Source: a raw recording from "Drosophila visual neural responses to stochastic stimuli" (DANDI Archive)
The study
The authors use two-photon microscopy to image neurons of the motion-detection circuit in the optic lobe of living fruit flies viewing visual stimuli. They alter ion channel expression in single cell types to ask how input timing relates to the speed tuning of motion detection. T4 cells (light edges) receive excitation from Mi1 and Tm3 and inhibition from Mi4 and CT1.

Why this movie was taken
It is one of many recordings, here from a female control fly with no manipulation listed; the collection also includes flies with cacophony calcium channel RNAi in Tm3. Axons of Tm3 neurons carry GCaMP6f (brighter when calcium rises; 930 nm excitation). One grayscale fluorescence panel. The clip is an excerpt (raw frames 713-1492 of 11369) with 4 raw frames averaged per movie frame, about 0.31 s each, 0 to 59.69 s. Times assume the stated 13 Hz; the series header says 3 Hz, taken to be an error. Frames appear already motion-corrected, so black margins and jumps are possible; smoothed by 1 px, fixed contrast, no bleaching correction. The stimulus shown during the clip is not stored; horizontal stripes or uniform flicker are probably stray stimulus light. Scale not recorded; orientation may be rotated or mirrored.

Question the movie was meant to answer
How does calcium in Tm3 axons vary over time in a control fly during a visual stimulus session, and where in the field?

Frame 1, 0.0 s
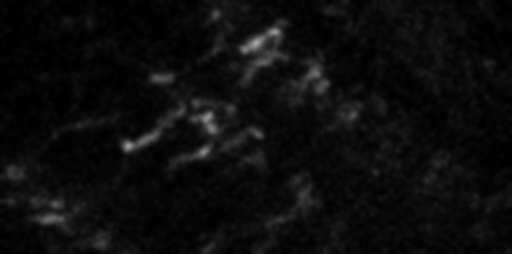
Tm3 neurons carry the light-increment (ON) signal through the fly's optic lobe, and here their axons report calcium through GCaMP6f. From other work, lamina L1 cells hyperpolarise when light rises and release less glutamate, which lifts inhibition from Tm3. That sign inversion is not one synapse's work: glutamate-gated GluClα and GABA-gated Rdl channels both contribute, and cell types downstream of L1 keep ON responses after losing GluClα individually [PMC6845231]. Each Tm3 crosses the medulla roughly along its column. In the deep medulla, its axon probably admits calcium through voltage-gated channels, including cacophony, and releases transmitter onto T4 dendrites before continuing to the lobula. T4 combines Tm3 and Mi1 excitation with offset Mi4 and CT1 inhibition, so the speed of Tm3's calcium rise and fall should help set which motion speeds T4 prefers. This control fly supplies a normal time course.

At the start, axonal calcium signal is modest and patchy: a few slender processes and bouton-like swellings stand out in the middle of the field and near one edge, while much of the neuropil is barely above background. The swellings are probably presynaptic sites along axons that pass in and out of the optical section. A single frame cannot separate active terminals from those with more indicator, or more of their length in focus; changes over time will.

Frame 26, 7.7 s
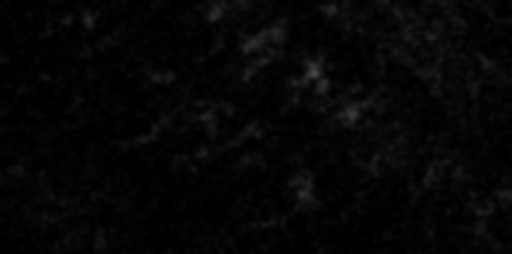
Different Tm3 processes raise and clear calcium one after another rather than together. Those near the left edge are already fading by 1.2 s as the central clusters peak. By 2.5 s the centre has dimmed, while long thin fibres and a curved, partly ring-shaped profile at the right edge flare; these have largely faded by 3.7 s. The centre and right-edge profiles keep their positions as they dim, so calcium transients fit better than axons slipping out of focus. The ring could be a cell body with a GCaMP-free nucleus or neurites wrapping something unlabelled.

Because the medulla is retinotopic, the order may reflect a light edge crossing neighbouring receptive fields, but the stimulus is not stored. Channel closure, calcium extrusion and buffering probably drive the fall, with GCaMP6f kinetics slowing its appearance. From 5.2 to 7.7 s the axons stay near a low level, with slight central recovery. Thus much of the brightness at the start was activity, not just indicator content.

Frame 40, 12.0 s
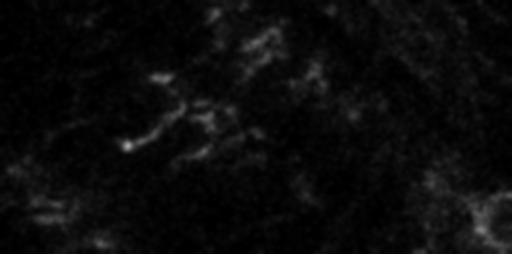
Tm3 axons go through a second bout of calcium entry, and again different processes respond at different times. After little change to 8.3 s, a bouton chain well right of centre, a lower-centre cluster and a bouton-bearing branch just below centre rise by 9.2 s; the first two peak near 9.8 s. A long thin process left of centre, ending in a bright spot, follows and peaks at 10.5 s with the left-edge processes, when the lower-centre cluster has already fallen. By 11.4 s nearly all are dim except that end spot. By 12.0 s the thin process and its neighbours flare again, along with the right-edge ring, while the chain and lower-centre cluster stay low.

This selective return argues against a uniform light artefact and suggests that each axon follows its own patch of visual input. The order differs from the first bout, which weakens the idea of one repeated edge sweep; changing, stochastic-type stimulation would fit. The ring goes from near rest to several times brighter within one 0.3 s step, in the same place as in the first bout, so active neurites are likelier than a slowly filling cell body or a chance focus shift.

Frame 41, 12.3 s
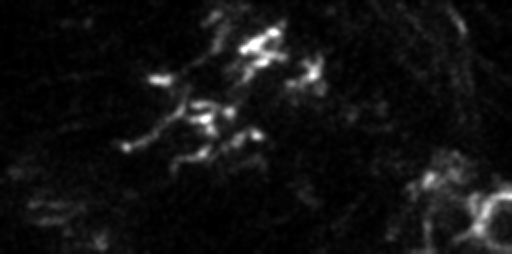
Many Tm3 axons now take up calcium almost together, within a single 0.3 s frame. The swellings across the centre go from faint to the brightest seen so far, and the right-edge ring and the neurites beside it rise with them. Such a fast rise suits depolarisation opening voltage-gated channels, probably including cacophony, with GCaMP6f fast enough to follow. Calcium is highest in bouton-like swellings, as expected if channels cluster at release sites, though thicker varicosities also hold more indicator.

The response is still selective: the long thin process left of centre, already active at 12.0 s, and the left-edge processes stay about level, and the bouton chain and lower-centre cluster that led the earlier bout do not join. Dark neuropil between axons stays dark, which argues against stray light. A bright patch or edge covering many columns could recruit these axons together. Fine fibres at the upper right appear with the right-edge neurites, as they did in the first bout, so they probably belong to the same active cells; central profiles keep their shapes, again favouring calcium over a focus shift.

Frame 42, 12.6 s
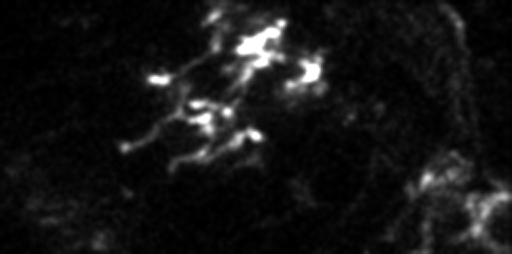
Calcium keeps building in the central Tm3 axons, so entry through voltage-gated channels still outpaces extrusion and buffering more than 0.3 s after the joint onset. The upper-centre cluster and the one right of centre gain most and now reach the display limit, which hides their true peak and makes neighbouring swellings seem to merge. The lower swellings brighten too, and the thin segments linking them become visible, so calcium is probably rising along the axon shaft as well as at boutons, through local channels or diffusion.

The long thin process left of centre, level a frame ago, begins to dim slightly, and the left-edge processes lose about a quarter of their signal. Neighbouring axons are therefore moving in opposite directions, as expected if each follows its own visual input. At the right edge, the ring also starts to dim and loses part of its outline, looking more like branching strands, which favours neurites over a cell body; its boutons still gain.

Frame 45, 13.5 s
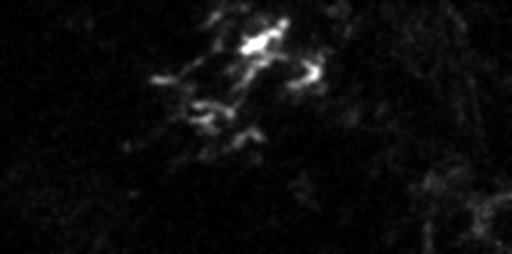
Tm3 axons now clear the calcium from their joint response, and they do so more slowly than they loaded it. The rise took one or two frames, whereas the central swellings fall steadily over 0.9 s and are still above the dim level seen before this bout. This asymmetry fits a brief depolarisation followed by channel closure, buffering and extrusion, with GCaMP6f's slow calcium release stretching the fall.

The lower swellings and the long thin process dim from 12.9 s, and the thin process has nearly gone by 13.5 s. The cluster right of centre holds through 12.9 s, with one of its boutons still brightening, then falls. Its drive may have lasted slightly longer. The upper-centre cluster shrinks but stays at the display limit, so its persistence could simply reflect a higher peak. Right-edge neurites fade too. The profiles keep their places, so falling calcium explains the dimming better than a focus shift.

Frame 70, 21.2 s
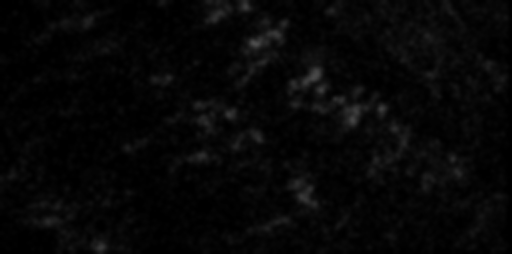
Tm3 axons finish clearing the joint response and then enter several seconds with little calcium entry. By 14.8 s even the upper-centre cluster, at the display limit at 13.5 s, has dropped to a faint outline, so extrusion and buffering remove most of the load within about 1.3 s once drive ends. The axons then stay flat from about 16 to 20.6 s, at the same level as the quiet spell after the first bout, probably because the visual input to these columns offers little light increment.

From 20.9 s calcium creeps back, and by 21.2 s the bouton chain right of centre, a lower-centre cluster, the central swellings and processes near the lower-left edge are modestly brighter. This is far weaker and slower than the onset at 12.3 s, so weak drive is likelier than a strong, sudden depolarisation. Since the quiet level never dipped below its earlier value, recovery from an undershoot is not needed to explain the rise, and bleaching is not evident. The chain and lower-centre cluster gain most, as at the start of the bout at 9.2 s. The right-edge ring does not take part.

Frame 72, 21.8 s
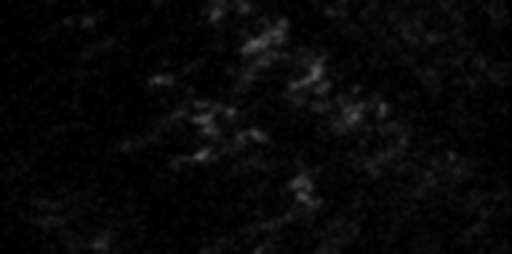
Tm3 axons keep gaining calcium slowly, a widening ramp with no step like that at 12.3 s. Over two successive frames the swellings left of centre brighten by about half and the upper-centre and right-of-centre clusters by about a third or less, while the lower branch and the thin process also gain; the lower-centre cluster rises by 21.5 s and holds, and the bouton chain right of centre stays level. Only the lower-left processes slip back a little. Weak visual drive now reaching the central columns would produce this, with entry in most terminals slightly ahead of extrusion.

Several central profiles change shape as well as brightness: separate swellings right of the upper-centre cluster now look like one continuous strand, and the upper-centre cluster lengthens. A calcium rise in the linking axon segments could do that, and a small tissue shift may contribute to the shapes. It is a poor explanation for the ramp itself, since the swellings gain in their old places while the chain and the right edge do not follow.

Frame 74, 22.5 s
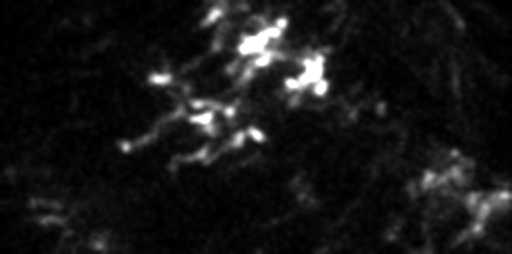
Tm3 axons now load calcium in a second large, near-joint burst, ending the weak state. The upper-centre cluster and the one right of centre lead, going from faint to the display limit within one frame, by 22.2 s, as expected if strong depolarisation opens voltage-gated channels. The swellings left of centre and lower down start in the same frame but keep climbing through 22.5 s, as does the long thin process, which lights along its length to its end bouton. The right-edge neurites join only at 22.5 s, with the lower-left processes; the right-edge profile again shows branching strands, favouring neurites over a cell body.

The lag probably reflects later or weaker visual drive in some columns. The thin process did not gain with the centre during the 12.3 s burst but now rises with its neighbours, so their relative timing is not fixed and probably depends on the stimulus. The bouton chain further right and the lower-centre cluster, both active at 21.2 s, merely hold their weak level, which argues against stray light. Central boutons stay in place, so a focus shift cannot explain most of the rise.

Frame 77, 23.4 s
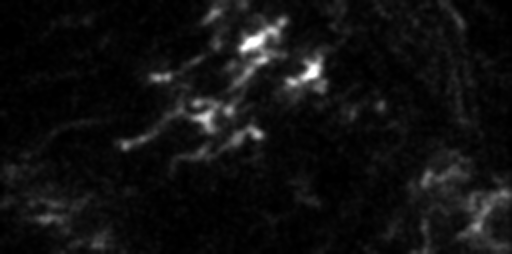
Tm3 axons hold their calcium load briefly and then begin clearing it, as after the 12.3 s burst. Most central terminals stay near peak through 22.8 s, when the right-edge neurites are at their brightest, having joined late. From 23.1 s central and right-edge processes decline together, so entry has probably fallen below buffering and extrusion, with GCaMP6f unbinding slowing the visible decay. The long thin process now fades alongside its neighbours and remains traceable at 23.4 s, unlike in the first burst, which again suggests that shared timing comes from the stimulus.

Boutons within one cluster appear to differ: right of centre, the lower bouton dims sharply by 23.1 s while the core stays at the display limit. Because the limit hides how far the core has already fallen, this need not mean faster clearance in the bouton; a small focus shift could add to it. Such a shift would also explain why swellings below the upper-centre cluster now form a continuous strand, and why a faint fibre appears on the left as most axons dim.

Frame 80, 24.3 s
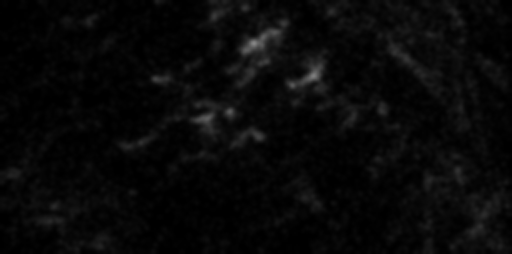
Tm3 axons now clear most of the calcium from their second burst, with no sign of renewed strong entry. The upper-centre cluster and the one right of centre leave the display limit by 23.7 s and drop at each later step to a modest level, so their decay is now readable: bright to dim in about 0.9 s, similar to the clearance after the 12.3 s burst. The thin process and the right-edge neurites fall over the same frames despite their later onset. Drive to these columns has therefore probably ended at about the same time, with extrusion, buffering and slow GCaMP6f unbinding setting the visible decline. Transmitter release onto T4 probably falls sooner.

The faint bouton chain further right and the lower-centre cluster no longer change because they are already back near their quiet level. A straight fibre at the upper right appears from 24.0 s; weak calcium entry or a small focus shift could explain it.

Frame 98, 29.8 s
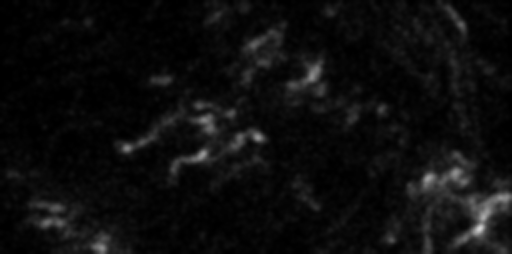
Tm3 axons finish clearing the second burst by about 25.2 s, stay quiet for nearly 4 s, then begin a third bout of calcium entry between 28.9 and 29.8 s. The balance is new. The right-edge neurites and their boutons, almost invisible through the quiet period, are now the brightest, though they joined last in the 22.2 s burst. The long thin process, a bouton-bearing branch below it and the lower-left processes also rise strongly, whereas the upper-centre cluster, an early leader last time, gains only modestly. Strong visual drive has therefore probably reached a different set of columns, with voltage-gated channels opening there first or most.

The bouton chain further right and the lower-centre cluster hold a weak signal while others go dark, yet barely change now, so they probably serve other receptive fields or have higher resting fluorescence. A small focus shift may help reveal the lower branch and the upper-right fibre, but recognisable central profiles in their old places favour a real calcium rise.

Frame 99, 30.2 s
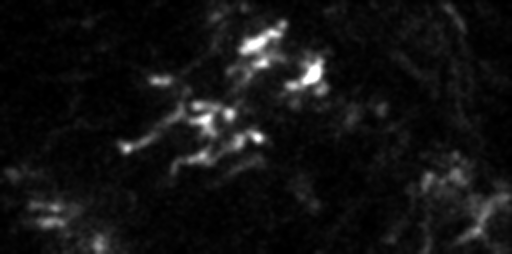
The third bout of calcium entry now shifts to the central Tm3 axons. Within one frame, the upper-centre cluster and the one right of centre go from modest signal to the display limit, as expected if strong depolarisation opens many voltage-gated channels. Swellings left of centre and a short process beyond them also rise, and the long thin process, its end bouton and the lower-left processes keep gaining. The upper-centre cluster was therefore late at 29.8 s rather than weakly driven.

The right-edge neurites and their boutons, which led a frame ago, already lose about a fifth to a third of their signal as the centre surges. At 22.2 s the centre led and the right edge followed; that order is now reversed, so the lag probably comes from the visual input rather than a fixed property of these axons. The fall matches the frame-to-frame clearance of the same neurites after the earlier bursts, so calcium removal after a brief drive is enough to explain it.

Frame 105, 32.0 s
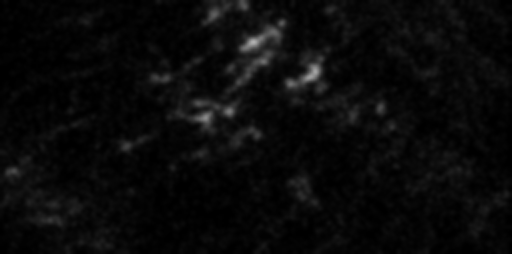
The central Tm3 axons complete their third burst and clear its calcium, while the columns that led finish earlier. Central swellings still gain at 30.5 s, stay near peak through 30.8 s, then fall to a modest level by 32.0 s, a decline of about 1.2 s like those after the two earlier bursts. The display limit hides the start of this fall in the two brightest clusters. Right-edge neurites lose signal from the start and are faint by about 31.1 s, and the bouton-bearing lower branch also declines ahead of the upper clusters. This staggered ending fits visual drive stopping at different times in different columns, with central profiles staying put as the right edge clears.

The strand below the upper-centre cluster again becomes continuous near the peak, as in the second burst, so calcium in the axon shaft probably contributes. Boutons near the top edge peak at 30.8 s and stay high until about 31.7 s, outlasting the lower swellings, while the bouton chain further right and the lower-centre cluster stay near their weak level. Clearance is therefore not simultaneous across the field.

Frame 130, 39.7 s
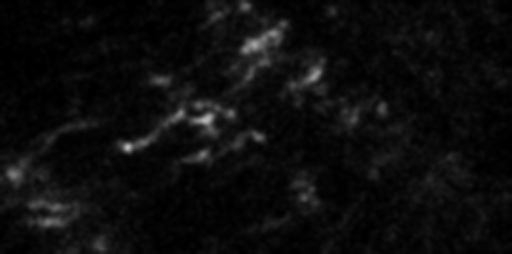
Tm3 axons clear the third burst by 33.2 s, stay quiet for about 4 s, then begin a fourth bout of calcium entry in stages. From 34.5 to 37.2 s the central terminals hold only a faint signal, suggesting little light increment in their columns. By 38.5 s the bouton-bearing lower branch, the bouton chain further right and the lower-centre cluster rise modestly, and the long thin process becomes traceable. By 39.7 s that process and its end bouton, the upper-centre cluster and the left-edge processes have loaded strongly, while the bouton chain has slipped back and the right-edge neurites stay silent.

The chain and lower-centre cluster also rose before the 22.2 s burst, so, contrary to the 29.8 s note, high resting fluorescence alone cannot explain them; they probably serve columns stimulated earlier. Major bouts now recur roughly every 8 to 10 s with differing membership, which could reflect repeated presentations with changing patterns. The lower branch loses its far end, perhaps through local clearance or a small focus shift.

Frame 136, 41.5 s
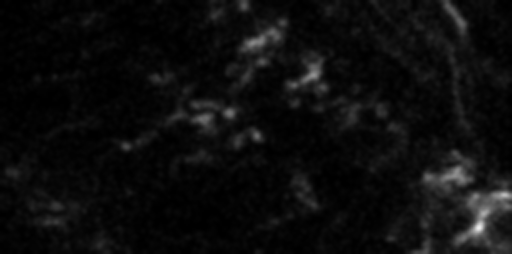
The fourth bout of Tm3 calcium entry now passes across the field, with each group clearing as the next loads. The left-edge and lower-left processes, the long thin process and the lower branch dim from 40.0 s, while the upper-centre cluster and the one right of centre peak near 40.3 s, then decline. The right-edge neurites, barely visible at 40.9 s, flare within one frame at 41.2 s and soften slightly by 41.5 s. So abrupt an onset suits strong depolarisation opening voltage-gated channels.

This left-centre-right order resembles the first bout, so an edge sweeping across neighbouring columns deserves more weight than the 12.0 s note gave it, although the reversed third bout would need the opposite direction or another pattern. Thin fibres above the right-edge boutons flare with them again, as in the first and joint bursts, so they are probably neurites of the same active cells. At 41.5 s the end bouton of the lower branch more than doubles and the right-of-centre cluster and lower-left processes recover, while the upper-centre cluster does not. That selectivity suggests fresh calcium entry beginning in some terminals more than a focus shift.

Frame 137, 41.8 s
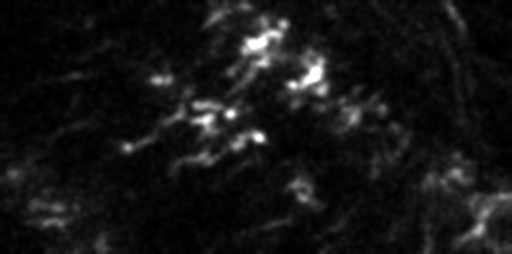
The central Tm3 axons load calcium again, only about 1.5 s after their 40.3 s peak, so the fourth bout has a second phase. Within one frame the upper-centre cluster and the one right of centre reach the display limit, and swellings left of centre and on the lower branch brighten in their old places, as expected if renewed depolarisation reopens voltage-gated channels. The entry is broad: the long thin process, lower-left processes, lower-centre cluster and bouton chain each roughly double, and the last two reach their brightest so far, though they barely joined the earlier strong bursts. This extends the selective recovery seen at 41.5 s.

The right-edge neurites and their boutons meanwhile lose about a fifth of their signal as the centre surges, repeating the right-then-centre order of 30.2 s. Visual drive may have moved back across these columns, which a single left-to-right sweep would not explain. A fall of this size is ordinary clearance for these neurites, and the upper-right fibre that accompanies them fades in step.

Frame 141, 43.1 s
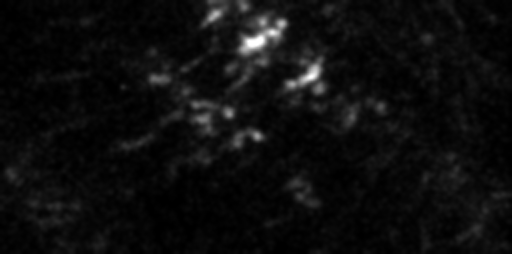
The central Tm3 axons finish the second phase of their fourth bout and begin clearing it. The upper-centre cluster and the one right of centre still gain slightly at 42.2 s, then shrink through 43.1 s, so extrusion and buffering probably now outpace calcium entry. The upper-centre core stays at the display limit, hiding how far it has fallen. Swellings left of centre, the lower branch and the long thin process dim from about 42.5 s to a modest level. Boutons at the top edge nearly double at 42.2 s and then fall more slowly, by about a third by 43.1 s, perhaps because visual drive lasts longer in those columns.

The right-edge neurites lose signal frame by frame until barely visible, with central profiles in place, as calcium clearance predicts. The bouton chain and lower-centre cluster, which stayed near their weak level through the second and third bursts, peak at 42.2 s and now fall by about half with the rest, further evidence that they follow changing input rather than resting fluorescence alone.

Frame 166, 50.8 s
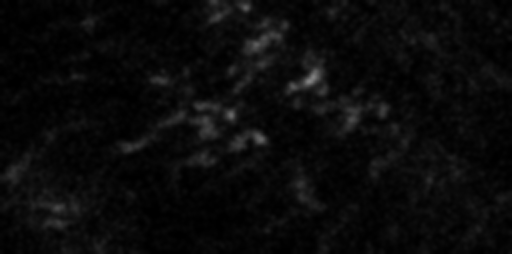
Tm3 axons clear the fourth bout quickly, then regain calcium broadly in two moderate pulses, without a strong burst. The central clusters, near the display limit at 43.1 s, are faint by 44.3 s, and most profiles reach their lowest level around 45.5 s, so extrusion and buffering have removed most of the load. At 46.8 s the central clusters, long thin process, lower branch and left-edge processes roughly double within one frame or nearly so, step up again at 47.4 s and peak at 47.7 s. They dip by 48.3 s and most rise to a second peak of similar overall height near 49.2 s, when the bouton chain also extends into a curved process. By 50.8 s the upper-centre cluster and chain have slipped back, while the lower-left processes have fallen less. The right-edge neurites respond only faintly, at the first pulse.

The stepwise onset suits repeated, moderate depolarisation of many columns more than a slow release from inhibition, so the slow creep from 20.9 s is a poor parallel. The return rules out bleaching as the main cause of the trough, and profiles keep their old places, so a focus change is not needed.

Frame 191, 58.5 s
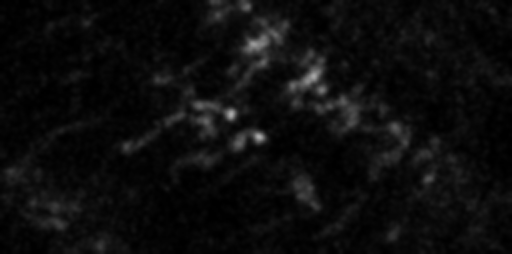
Tm3 axons finish clearing the weak rise of about 49 s, stay quiet for around 4 s, then load calcium again across most of the field in two moderate pulses. By 53.2 s the long thin process and lower-left processes have almost vanished, while the upper-centre cluster, the one right of centre and the bouton chain keep faint outlines until 56.0 s. At 56.9 s nearly every group, including the right-edge boutons, rises two- to three-fold within one frame; much of this has gone by 57.5 s. A second rise peaks at 58.2 to 58.5 s, when the bouton chain extends through a curved process. The right-edge ring itself stays nearly silent.

Such broad, simultaneous recruitment suggests a light increment covering many columns, with voltage-gated channels admitting less calcium than in the earlier bursts, and the paired pulses repeat the pattern at 47.7 and 49.2 s. The bouts keep recurring about every 10 s, consistent with repeated stimulus presentations. Boutons reappear in their old places and the neuropil between them stays dark, favouring calcium over stray light, although a small focus change could sharpen the fine fibres.

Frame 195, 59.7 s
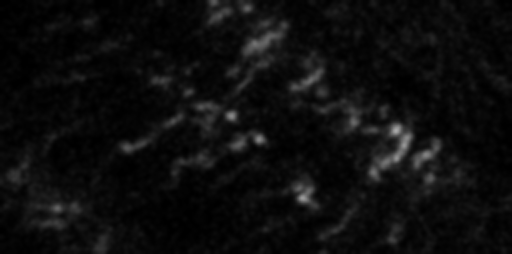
The Tm3 axons end the clip with calcium activity moving from the central terminals to the curved process beyond the bouton chain. This process and the bouton at its upper end more than double over about 0.9 s and then level off, while the neighbouring strand and the lower-centre cluster also rise. Over the same frames, the cluster right of centre fades and the upper-centre cluster softens, so extrusion and buffering there probably outpace entry. The long thin process roughly holds.

The curved process is not the right-edge ring that flared in the earlier bursts, which stays near rest here; different axons on that side evidently answer different parts of the stimulus. A light increment reaching neighbouring columns in turn would suit this. The rise is more gradual than the one-frame onsets, suggesting weaker or slowly increasing drive. Because the curved process and lower-centre cluster also sharpen, a small focus shift may contribute, but the opposite changes elsewhere argue against a field-wide light artefact.

Across the minute, this control fly's Tm3 axons load and clear calcium repeatedly, with membership and order that change between bouts, as expected if timing follows the visual input.

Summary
Tm3 neurons carry light-increment signals to T4. From other work, brighter light relieves inhibition of Tm3 through glutamate- and GABA-gated channels [PMC6845231]; Tm3 then depolarises and calcium enters its axon terminals to drive transmitter release. GCaMP6f reports that calcium here.

Terminals loaded calcium one group after another from 0 to 3.7 s, then rested. Activity resumed in separate groups from 9.2 s, with a near-joint burst at 12.3 s that was clearing by 13.5 s. Bursts followed at 22.2 s (centre first), 29.5-30.8 s (right edge, then centre) and 38.5-42.2 s (left, centre, right, then centre again). Weaker, broader bouts came as paired pulses at 47.7 and 49.2 s and at 56.9 and 58.5 s, the last passing to a curved process on the right by 59.7 s. Strong onsets took one or two frames, while clearance took about 1 s, as expected from extrusion, buffering and slow indicator unbinding. Changing order and membership suggest that visual input, rather than a fixed sequence among axons, sets the timing.

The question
The movie answers this partly. It clearly shows that calcium varies as brief transients separated by seconds of quiet, concentrated in bouton-like swellings, and that groups differ. At 13.5 s the upper-centre cluster is bright while the long thin process has nearly gone; at 41.5 s the right-edge neurites dominate; at 59.7 s the curved process does. At 24.3 s most are dim.

It cannot tie any transient to a stimulus, because none is stored, or measure peaks hidden by the display limit. Small focus shifts remain possible, though bright profiles keep their places. The frame rate is inferred, and one control fly shows nothing about cacophony's contribution.

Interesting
First, bouts recur. The four strong bursts peak at 12.6, 22.8, 30.5 and 42.2 s, 8 to 12 s apart, and the weaker bouts begin at 46.8 and 56.9 s. Two other control flies in this collection show activity repeating about every 10 s, with 4 to 5 s of quiet most clearly in one. Repeated presentations, each lasting several seconds, are therefore likeliest; a slow internal rhythm is less so. Confidence in the recurrence is fairly high; in its cause, moderate. Align the full recording to the stimulus log and image in darkness.

Second, the right-edge neurites follow the centre at 2.2 s and 22.5 s but precede its surge at 30.2 s and 41.8 s, and stay nearly silent in the last two bouts. This could reflect changing edge direction across retinotopic columns, or a different Tm3 compartment or layer. I am fairly sure of the reversal, unsure of its meaning. Map receptive fields, present edges in opposite directions and trace single labelled cells.

Third, the bouton chain and the lower-centre cluster, though apart, rise and fall together (correlation 0.94 over the minute) but only loosely with the upper-centre cluster (about 0.3). They could be branches of the same cells or columns seeing the same part of the stimulus. Confidence in the pairing is high; in its cause, low. Use sparse labelling, receptive-field mapping and fast volumetric imaging.

